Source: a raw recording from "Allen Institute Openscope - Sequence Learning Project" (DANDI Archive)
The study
Head-fixed mice on a running wheel passively watch three 2 s greyscale natural movie clips (A, B, C) while multi-plane two-photon imaging records four visual cortical areas at two depths each. Random-order sessions come before and after training sessions, in which A-B-C repeats for 50 min. The collection was made to ask whether cortical neurons come to predict a learned sequence, and whether this is common to several areas.

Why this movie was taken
It is one excerpt of many, not chosen for its content, from a training session (repeats 239-249 of 500, 24 min in; two earlier training sessions). Awake female mouse 677038, 113 days old, Cux2-CreERT2;Camk2a-tTA;Ai93: GCaMP6f in upper-layer excitatory neurons brightens when a cell fires. Posteromedial visual cortex (PM), 175 µm deep, single plane. Left: fluorescence, fixed contrast. Right: same field as dF/F against each pixel's median in this clip, 0% black to +33% white; steady brightness is removed and flickering speckle is noise. 142 frames, about 0.42 s apart (4 raw frames averaged), 0-59.26 s; 1.17 µm per pixel. Clips run back to back without grey: A starts at 2.8 s, B at 4.8 s, C at 6.8 s, then every 6 s each. The wheel record is near 0 cm/s (at most 2). Motion-corrected by the authors, smoothed; brief events are blurred.

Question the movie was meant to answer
Does activity in this PM field change over time, where, and does any change relate to the timing of clips A, B and C?

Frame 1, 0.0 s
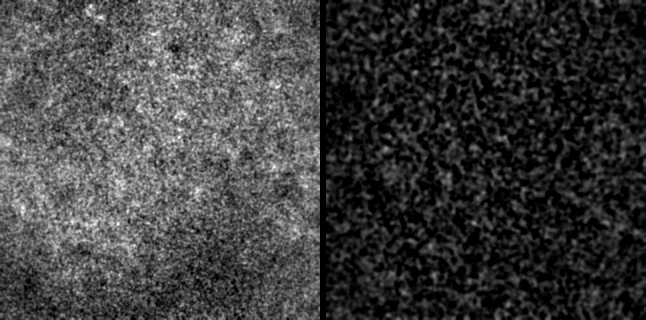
The tissue is layer 2/3 of posteromedial cortex, a higher visual area where excitatory pyramidal neurons combine input from primary visual cortex, the visual thalamus and their neighbours. When one of these neurons fires, calcium enters through voltage-gated channels, binds GCaMP6f and brightens the cell; the signal then fades over several hundred milliseconds as calcium is cleared, so each 0.42 s frame reports recent spiking rather than single spikes. In other work, firing in this layer is sparse, and quiet GCaMP6f cells are dim. That fits the resting fluorescence here, a grainy haze of mixed somata and neuropil (dendrites and axons) with a few brighter spots, and darker areas that are probably vessels or their shadows.

The experiment asks whether this well-rehearsed A-B-C sequence evokes activity locked to particular clips, or even ahead of them as prediction would require. The mouse is barely moving, so running should add little drive.

By the stated timing, clip B is playing now, and no single cell stands out: the dF/F map shows fine speckle and no clear cell-sized transient. The haze itself, though, sits about 3% above its level for the clip as a whole, in bright and dim tissue alike. One frame cannot say whether that comes from neuropil or from light.

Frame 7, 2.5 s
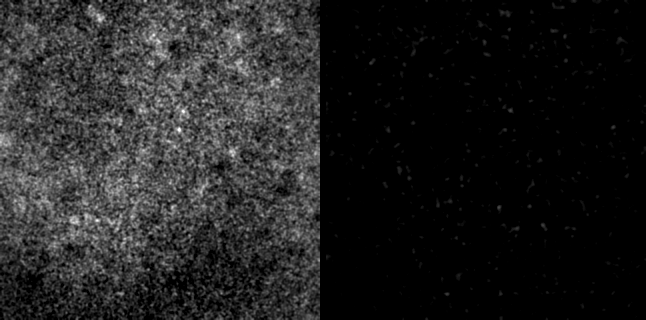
One layer 2/3 cell, probably a pyramidal neuron, fired briefly: at 0.8 s a compact, roughly soma-sized spot in the upper left brightens in both panels. It is absent at 0.4 s, leaves only a trace at 1.3 s and then merges with the speckle. That fast rise and fall fits a short burst of a few spikes, with GCaMP6f dimming as calcium is cleared. The event falls close to the change from clip B to C, but at this frame spacing it could be a late response to B, an early one to C or a spontaneous burst; only repeats can separate these.

The wider tissue signal wavers, recovering around 1.7 s and falling to its lowest at 2.5 s. Shared neuropil activity may have dropped, but a slight change in focal depth could also dim the whole field. No cell lights up at 2.5 s, just before A, so this cycle shows no visible anticipation of A. The faint patch at 0.0 s did not persist and was probably noise or part of this diffuse fluctuation.

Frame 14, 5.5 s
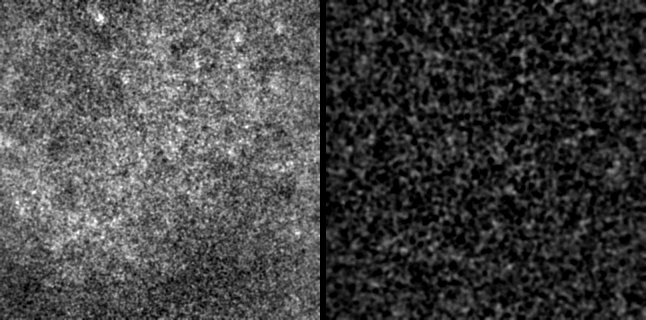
One layer 2/3 cell probably fired a short burst near the change from clip A to B. A soma-sized spot near the top of the field, left of centre, stands out in dF/F at 5.0 s, then falls back toward the speckle by 5.5 s, as expected if GCaMP6f dims while calcium is cleared. B starts at 4.8 s, so this could be a fast response to B, a late one to A, or spontaneous firing. The spot was already visible at rest, so the dF/F rise, not its brightness alone, is the evidence for activity.

The whole field also brightens at 2.9 s, just after A starts, dims by 4.2 s, and rises most strongly at 5.5 s, during B. The dim lower tissue brightens too, which hints at light from the clips leaking into the detector; shared neuropil activity remains possible. That also offers another explanation for the earlier dip at 2.5 s. This widespread rise therefore cannot yet be read as a population response.

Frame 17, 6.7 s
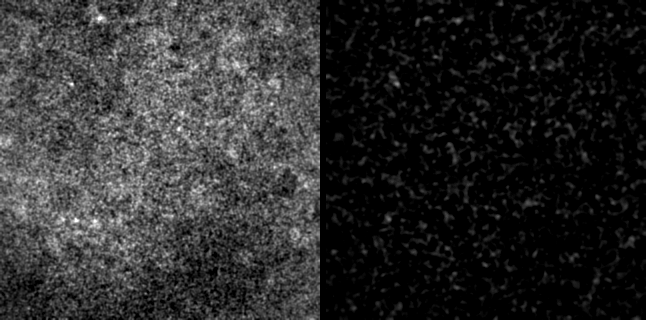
The shared rise seen during clip B ebbs over this interval. The dF/F signal falls at each step from 5.5 to 6.7 s, across bright and dim tissue alike, and is lowest just before C starts at 6.8 s. Calcium clearing from neuropil after a shared burst of activity could produce such a decline, but so could less stray light as the images in clip B change. The fall spans the whole field, including the dim lower tissue, so it does not settle which.

Against this fading background, no layer 2/3 cell shows a clear, sustained transient. One small spot in the upper left stands out in both panels at 6.7 s, perhaps the start of a weak burst, though it is barely above the speckle. If this is the cell that brightened at 0.8 s, it would be active at nearly the same point in the six-second cycle, around the change from B to C. One faint frame cannot establish that, and a burst this early would not by itself show prediction of C.

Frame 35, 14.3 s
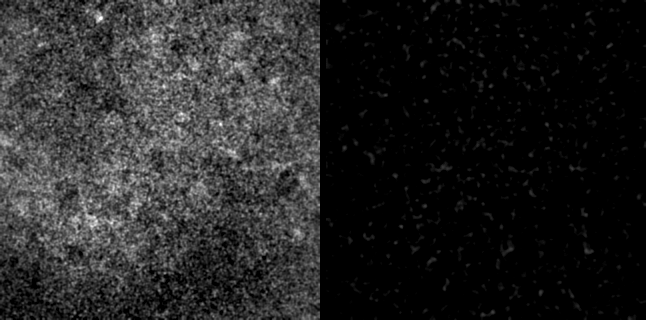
One layer 2/3 cell fired the strongest burst so far as clip A gave way to B. The soma near the top of the field, left of centre, is quiet at 10.5 s, saturates both panels at 10.9 s, 0.1 s into B, and fades over 11.3 and 11.8 s as calcium is cleared. A second, smaller burst follows at 13.0 s, 0.2 s into C, and the cell is back at baseline by 14.3 s. It appears to be the cell that brightened at 5.0 s, also just into B, so it has now fired at two successive A-to-B changes. Late A drive, a fast response to B and anticipation of B would all look like this, and the burst at 13.0 s shows that its firing is not confined to that change.

A second cell, in the upper-left corner, fired a brief strong burst late in A, bright at 10.1 s and fading at 10.5 s. A weaker rise at the upper left edge at 9.7 s, 0.9 s into A, is probably a third cell.

The diffuse signal roughly repeats its earlier course: up early in A, down late in A, strongest in B, low late in C. This suggests locking to the clips, but the dim tissue rises too, so stray screen light remains a likely source alongside shared neuropil activity.

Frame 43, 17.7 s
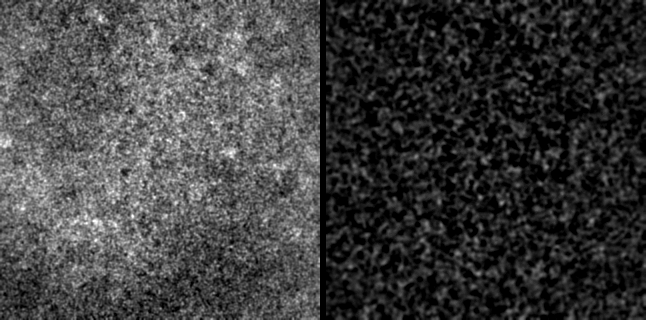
Two layer 2/3 cells fired in turn during clip A. A soma in the upper right of the field, with no sign at 14.7 s, saturates dF/F at 15.1 s, 0.3 s into A, and is almost gone by 15.6 s. At 15.6 s, 0.8 s into A, a second soma at the left edge, in its upper part, brightens strongly and fades by 16.0 s. Loss of most of the signal within one 0.42 s frame fits a short burst followed by calcium clearance, and the tissue landmarks stay in place, so lateral movement is an unlikely cause. Both lags suit a visual response to A. The left-edge cell also rose weakly at 9.7 s, at nearly the same point in A, which makes chance firing less likely for it; the upper-right cell has no repeat.

The cell near the top rises only weakly at 16.8 s, as B begins, and is at baseline by 17.7 s. Its bursts at 5.0 and 10.9 s fell at the same change, so it may be driven there each time with very different strength.

The diffuse signal falls late in A, at 16.4 s, then jumps within 0.4 s of B starting, a third similar B rise. Dark areas brighten too and lose contrast, as added screen light would produce; shared neuropil activity may contribute, but the rise alone does not show prediction.

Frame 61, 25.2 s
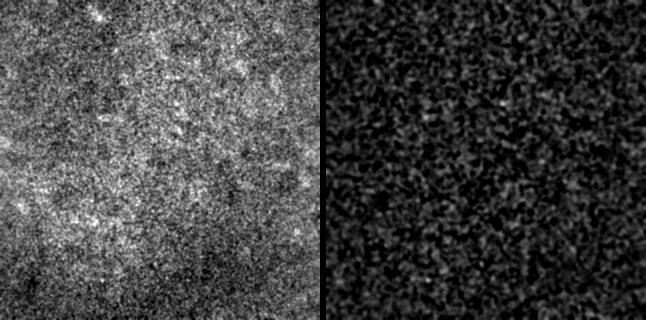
Layer 2/3 cells fire strongly in both clips C and A here. At 19.3 s, 0.5 s into C, a soma in the upper half of the field, just right of centre, saturates both panels, while another nearer the top right brightens more weakly; both have faded by 19.8 s. At 22.7 s, 0.1 s before B, a soma at the top edge, just right of centre, saturates both panels after no sign at 21.4 s, leaving only a faint trace by 24.0 s. That decay fits calcium clearance, and the landmarks do not shift sideways, so firing is the likelier cause even though the edge clips the soma. A late A response, spontaneous firing and anticipation of B all fit its timing.

The upper-left cell seen at 0.8 s brightens again at 24.8 s, exactly four cycles later, as B gives way to C. The compact spot in the upper left at 18.9 s is more than a soma's width away and is probably another cell, although the first cell also rises faintly then. A weak soma-sized rise in the upper field, left of centre, appears at 21.4 s, 0.6 s into A.

The diffuse signal is lowest late in A and high early in B, eases late in B, and is high again at 25.2 s, early in C, so B alone does not set it.

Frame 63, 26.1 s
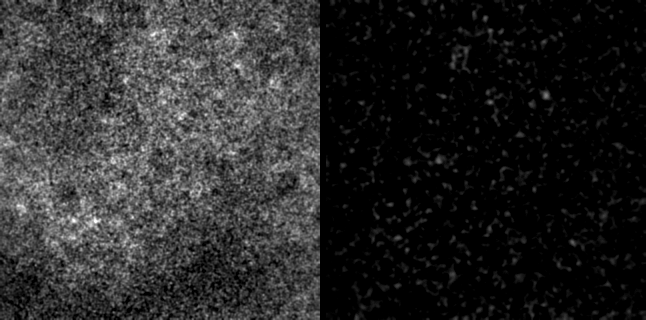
The shared signal collapses late in clip C, much as it did at 2.5 s. The dF/F haze thins slightly at 25.6 s, then drops sharply across the whole field by 26.1 s, 0.7 s before A. The fall includes the dim lower tissue, so less stray screen light could explain it, along with less neuropil activity.

Other small spots and round dark areas stand out more once the haze drops, as they would if a uniform veil of light lifted. The pattern of somata and dark areas otherwise keeps its position and sharpness, so a shift of the brain or of the focal plane is not needed to explain the change. The soma near the top is inactive throughout, so its faintness at 26.1 s does not mark the end of a burst.

One layer 2/3 cell right of centre, in the upper half, may fire weakly at 26.1 s: a small spot stands out there in dF/F. A fainter, roughly soma-sized ring in the upper field, left of centre, appears in the same map. GCaMP6f largely excluded from a nucleus would look like this, but the ring barely exceeds the speckle. Nothing here clearly anticipates A.

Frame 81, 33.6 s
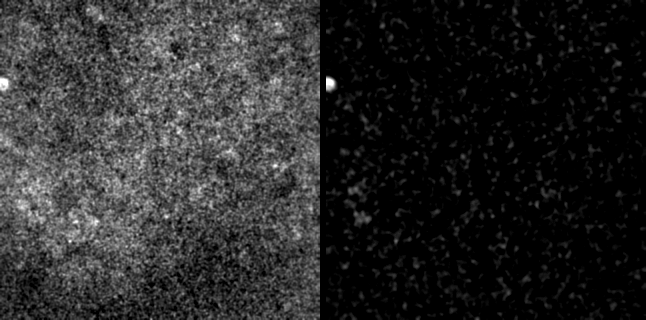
One layer 2/3 cell at the upper left edge fired a very strong burst early in clip A: its soma saturates both panels at 33.6 s, 0.8 s into A, after no sign at 32.4 s. It is probably the cell that brightened at 15.6 s, exactly three cycles earlier, and more weakly at 9.7 s. Three events between 0.8 and 0.9 s into A are the best evidence so far for firing locked to a clip, and this lag suits a visual response to A better than anticipation of it. The cell stayed quiet throughout the A clips that began at 20.8 and 26.8 s, so the response is unreliable from cycle to cycle.

A second cell, at mid-height near the left edge, fired a weaker burst at the start of A: it is already bright at 26.9 s, 0.1 s in, stays so at 27.3 s, and is back at baseline by 28.6 s. It is not clearly active in the next A. Two other cells in the upper right rise weakly, one at 28.6 s, late in A, at the site of the faint spot of 26.1 s, and one at 31.1 s, 0.3 s into C.

The diffuse signal again bottoms late in A, rises in B, drops just before C and recovers as C begins, so its cause remains unresolved.

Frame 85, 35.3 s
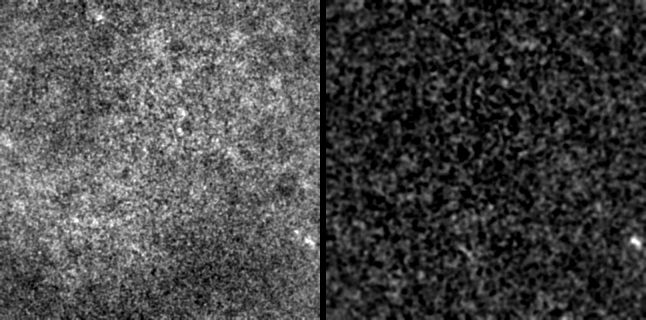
Two different layer 2/3 neurons in the lower right probably fire in turn, one during each clip. The first, in the dim lower tissue, gives a weak soma-sized rise at 34.0 s, 1.2 s into A, and is gone by 34.5 s. The second, near the right edge, brightens strongly in both panels at 35.3 s, 0.5 s into B, with no sign at 34.9 s. That lag suits a visual response to B, but its slightly elongated shape could be a partly focused soma or a thick dendrite, and neither event has a repeat yet.

The left-edge cell that saturated at 33.6 s leaves only a faint trace by 34.0 s. Calcium clearance after a brief burst probably explains this, though a small lateral shift could also hide a cell at the edge.

The diffuse signal is lowest late in A, barely up at 34.9 s, and jumps across bright and dim tissue by 35.3 s. The rise therefore follows B's onset rather than anticipating it, whether it comes from neuropil or screen light.

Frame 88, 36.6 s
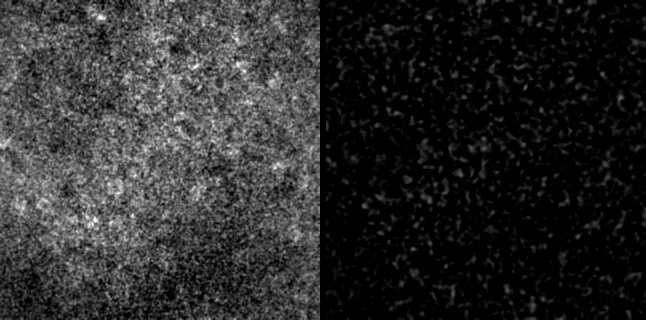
The shared signal stays high through most of clip B, is strongest near 35.7 s, then collapses between 36.1 and 36.6 s, just before C. A low point also preceded C at 6.7 s, so the dip probably follows late B content. Bright and dim tissue fall together, and faint ring-shaped somata in the lower left stand out better afterwards, as expected if a uniform veil of screen light lifted. Calcium clearing from neuropil could add to the drop, but its abruptness after a plateau favours light.

The right-edge cell that flared at 35.3 s has nearly faded by 35.7 s, keeping about a fifth of its rise above the local background. Other strongly active cells here, such as the one at 15.1 s, lose their signal about as quickly, and the field does not move sideways, so a brief burst followed by calcium clearance is the likeliest reading; a momentary change in depth cannot be fully excluded.

No layer 2/3 cell fires convincingly; one faint spot in the upper field, left of centre, at 36.1 s barely exceeds the speckle. The upper-left cell is silent just before C, so nothing visible anticipates that clip.

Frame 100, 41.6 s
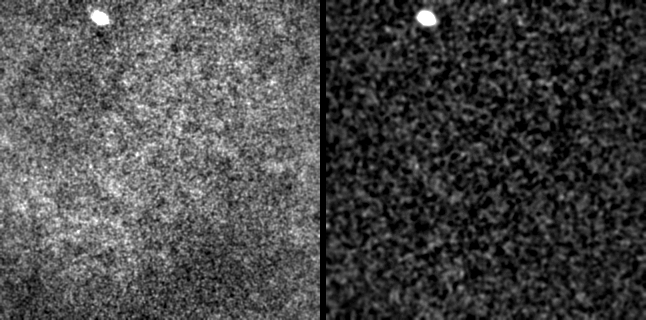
The layer 2/3 cell near the top, left of centre, is firing its strongest visible activity. Its soma is at baseline at 40.3 s, saturates both panels by 40.8 s as clip A gives way to B, and is still saturated at 41.6 s. The GCaMP6f signal from one brief burst would usually have faded noticeably by then, so repeated or sustained spiking is likely. The shared signal is well below its B level at 40.8 s, so stray light cannot explain the rise. This is the same change at which the cell fired at 5.0 and 10.9 s, and weakly at 16.8 s, although it was quiet at the three changes since. Because a frame pools about 0.4 s, a fast visual response to B, late A drive and anticipation all remain possible.

During C, another cell right of centre fired a strong burst, bright at 37.4 s and brighter at 37.8 s. A weaker cell left of centre at mid-height also rises at 37.8 s, 1.0 s into C, and one at the right edge fires at 38.2 s and fades over 38.7 s. The left-hand cell active at the start of A at 26.9 s brightens again at 39.1 s, 0.3 s into A, which hints at a response to that clip's opening.

The diffuse signal again rises by 41.6 s, within B.

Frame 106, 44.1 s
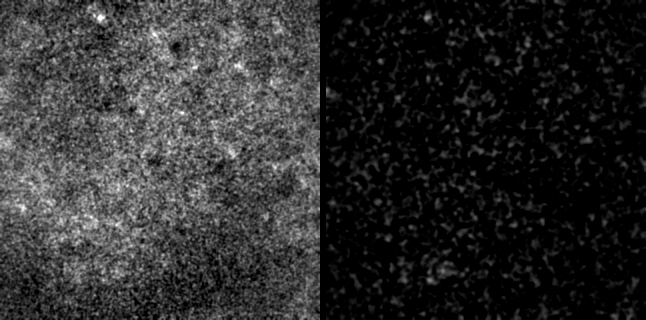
The strongly active layer 2/3 cell near the top stops firing late in clip B, and GCaMP6f reports its calcium clearing. Its soma is still saturated at 42.0 s, smaller and dimmer at 42.4 s, and only a trace by 42.9 s. Saturation hides exactly when spiking ended.

A soma in the upper left flares at 42.9 s, 0.1 s into C, and fades through 43.3 s. It sits where the events at 0.8 and 24.8 s did, and fires at the same point in the cycle, so one cell is probably active around the B-C change in some cycles only. So early in C, late B drive reaching it with a delay is as plausible as anticipation, and a response to C itself would have to be very fast. A smaller soma in the upper field, right of centre, brightens only at 43.3 s, 0.5 s into C; it rose more weakly at 31.1 s, 0.3 s into C, so it may respond to the opening of that clip.

The shared signal falls late in B, partly recovers in C, and drops again by 44.1 s, as at 26.1 s. Dark round areas re-emerge as they did then. Repetition at the same point in C makes a stimulus-locked loss of screen light much likelier than a chance focus shift.

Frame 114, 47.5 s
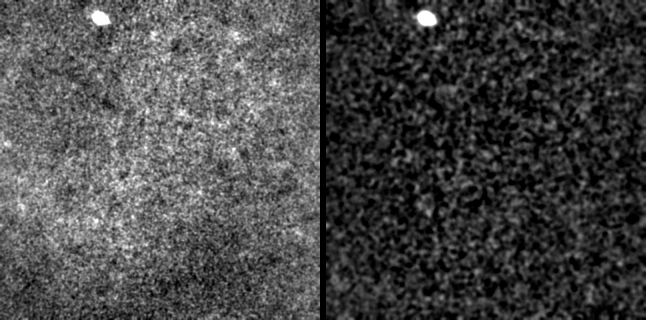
The layer 2/3 cell near the top has fired a strong burst around the A-to-B change for a second cycle running. Its soma is at baseline at 46.2 s, already saturates both panels at 46.7 s, 0.1 s before the stated B onset, and remains saturated at 47.1 and 47.5 s. Since a frame pools about 0.4 s, spiking may have begun just before B or within its first moments, so late A drive and anticipation are at least as plausible as a fast response to B. At 46.7 and 47.1 s, a thin streak extends obliquely from near the soma. The same line brightened at 40.8 s, the start of the previous burst, so it is probably a dendrite of this cell filled with calcium by back-propagating spikes; its loss by 47.5 s fits rapid clearance from a thin process.

The upper left-edge cell fires again in A, rising at 45.4 s, brighter at 45.8 s and nearly gone at 46.2 s. This is probably its fourth burst at 0.6 to 1.0 s after onset, which favours an intermittent visual response to A. The left-hand cell at mid-height brightens at 45.0 s, 0.2 s into A, as it did at 26.9 and 39.1 s. A cell in the lower right also fires briefly at 46.7 s.

The diffuse signal again bottoms late in A and rises in B.

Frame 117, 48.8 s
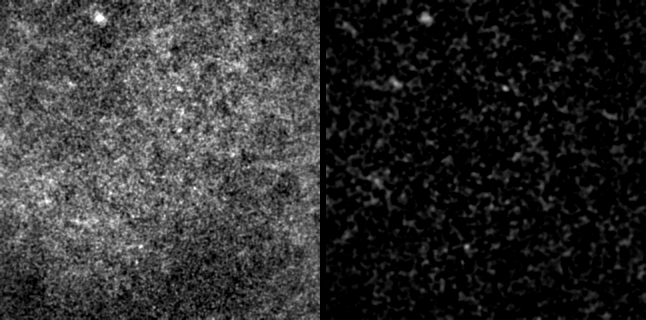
The layer 2/3 cell near the top has probably stopped its strong firing, and GCaMP6f now reports calcium clearing from its soma. The saturated area shrinks at 47.9 s and again by 48.3 s, and a weak dF/F spot is left at 48.8 s, as B gives way to C. The decline comes slightly later in the cycle than in the preceding one, where the soma was down to a trace 0.1 s into C. Two bursts with similar onsets and similar durations, of well over a second, still fit a link to the sequence. They do not separate late A drive, a fast B response and anticipation.

The shared signal stays fairly high through B, then collapses between 48.3 and 48.8 s in bright and dim tissue alike. The same drop came just before C at 36.6 s, which again favours less screen light over calcium clearance alone; losing that light also slightly exaggerates the soma's last step down.

The upper-left cell is beginning to brighten at 48.8 s, at the same site as its bursts at 0.8, 24.8 and 42.9 s. The signal is weak so far, but its place and timing match, which strengthens its tie to the B-C change.

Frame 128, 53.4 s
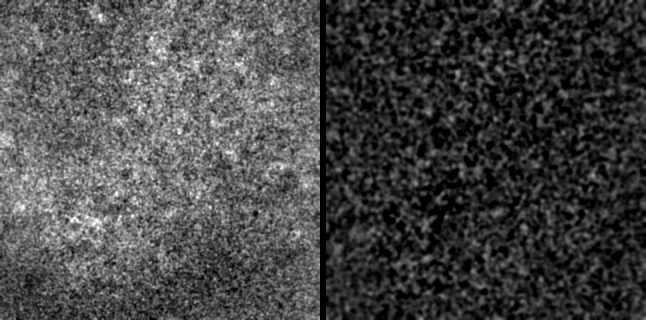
Several layer 2/3 cells repeat earlier firing at nearly the same point in their clip. The upper-left cell peaks at 49.2 s, 0.4 s into C, a second cycle running around the B-C change. The soma right of centre in the upper field brightens with it, as it did early in C at 43.3 s. A third cell, left of centre at mid-height, is bright at 49.6 and 50.0 s and gone by 50.4 s; it was active at 37.8 s, also about a second into C. A fourth, in the upper field left of centre, brightens at 51.7 s, 0.9 s into A, and is probably the one that rose weakly at 21.4 s in A. Such repeats suit responses to particular moments of the clips that occur in only some cycles.

The cell near the top does not extend its run of bursts to a third cycle. Its soma is quiet at 52.5, 53.0 and 53.4 s, a phase by which it was saturated in both preceding cycles, so its link to the A-to-B change is intermittent. A different cell, in the lower left, fires a brief strong burst at 53.0 s, 0.2 s into B, with no repeat so far. The upper left-edge cell shows no burst in this A.

The diffuse signal again falls late in C and late in A, then jumps in B across bright and dim tissue, as screen light would.

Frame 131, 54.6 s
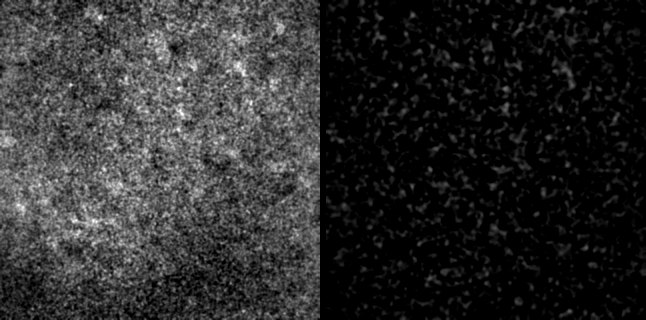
The shared signal holds fairly steady through most of clip B, then collapses between 54.2 and 54.6 s, 0.2 s before C. Matching drops at 36.6 and 48.8 s tie this step to late B content. Bright and dim tissue again fall together after a plateau, whereas clearance of neuropil calcium should look more gradual and weaker where tissue is dim, so less screen light remains the likelier main cause. A rounded soma at the left edge and dark round areas in the upper field stand out better afterwards, as lifting a veil would allow, though a slight focus shift could contribute.

No layer 2/3 cell fires convincingly. The cell near the top stays quiet throughout the sampled part of B, so its missing burst was not merely delayed, which strengthens the case for intermittent firing. A faint ring in the upper left and a diffuse patch left of centre at 54.2 s last one frame and barely exceed the speckle. No cell visibly anticipates C.

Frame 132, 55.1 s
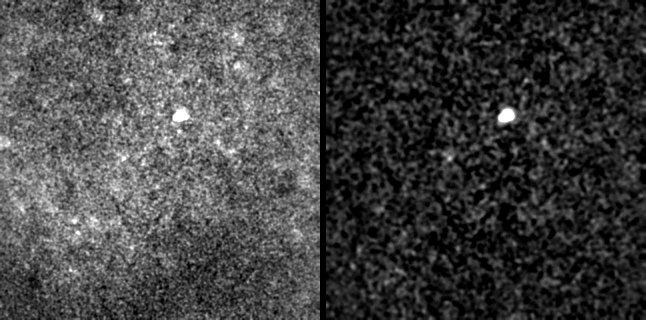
A layer 2/3 cell in the upper half of the field, just right of centre, probably fired a very strong burst around the change from clip B to C. Its GCaMP6f signal saturates both panels at 55.1 s, 0.3 s into C, after only a faint resting spot there at 54.6 s. Nearby landmarks hold their positions, so a large shift is unlikely, and the shared background rises by only a small fraction of the soma's change. The same site saturated at 19.3 s, 0.5 s into C, exactly six cycles earlier by clip count, and rose faintly at 31.1 s, again early in C. That repetition favours an intermittent visual response to the opening of C, although each frame blurs several hundred milliseconds, so late B drive and anticipation remain open. Most C clips passed without a clear burst here, so the response is unreliable.

A much fainter spot left of centre, a little below mid-height's active cell of 49.6 s, is about two soma widths from it and is probably a different cell or noise.

The diffuse signal recovers as C begins, in bright and dim tissue, again compatible with returning screen light.

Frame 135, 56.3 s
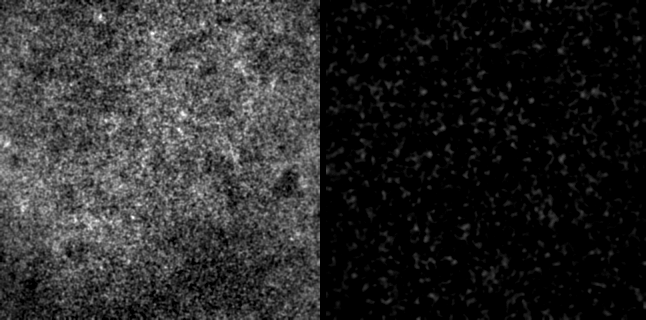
The layer 2/3 cell just right of centre ends its burst during clip C. Its soma still saturates both panels at 55.5 s, is a weak dF/F spot by 55.9 s and is lost by 56.3 s. Two bright frames suggest several spikes or a short train, followed by GCaMP6f dimming as calcium is cleared.

A second cell, near the left edge a little below mid-height, fires a brief, strong burst of its own. It is absent at 55.1 s, saturated at 55.5 s, 0.7 s into C, and nearly gone by 55.9 s. That lag suits a visual response to C, but the cell has no clear counterpart in earlier C clips, so spontaneous firing is equally possible. It lies about 25 µm from the left-hand cell active at the start of A at 26.9, 39.1 and 45.0 s, more than a soma's width, so the two are probably different neurons.

The shared signal then collapses at 56.3 s, 0.5 s before A, in bright and dim tissue, as it did late in C at 2.5, 26.1 and 44.1 s. This again fits less screen light, which also deepens the last fade of both somata. No cell visibly anticipates A.

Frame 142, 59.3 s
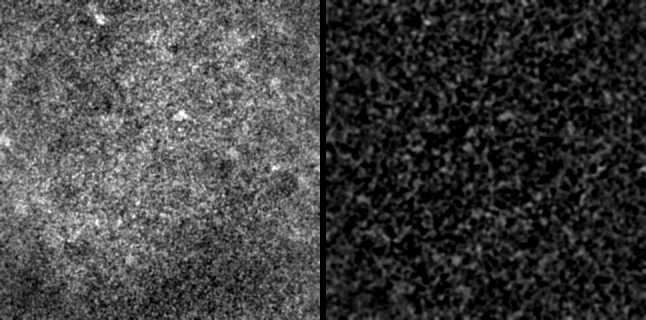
Several layer 2/3 cells fire together during clip A. At 57.6 s, 0.8 s into A, the upper left-edge cell saturates again, its fifth event at 0.6 to 1.0 s after onset in ten A clips. The cell in the upper field left of centre, active at 51.7 s, also 0.9 s into A, brightens with it. A neighbour nearer the top and a soma in the lower left, which saturates, join them without a clear earlier match. All are nearly gone by 58.0 s. For the two repeating cells, an intermittent visual response to one moment of A is the best reading.

Another cell, right of centre and a little above mid-height, fires a brief, strong burst at 58.4 s, 0.4 s before B, with no sign at 58.0 s and only speckle by 58.8 s. Without a repeat, late A drive, spontaneous firing and anticipation of B cannot be separated. The cell near the top shows at most a weak rise 0.5 s into B, a second cycle without its strong burst.

The diffuse signal rises as A begins, bottoms at 58.4 s, stays low at B's onset and jumps across bright and dim tissue by 59.3 s. Over this minute that rhythm follows the clips reliably, probably largely as screen light, while some individual cells return to the same moment of a clip but skip many cycles. None of this establishes prediction.

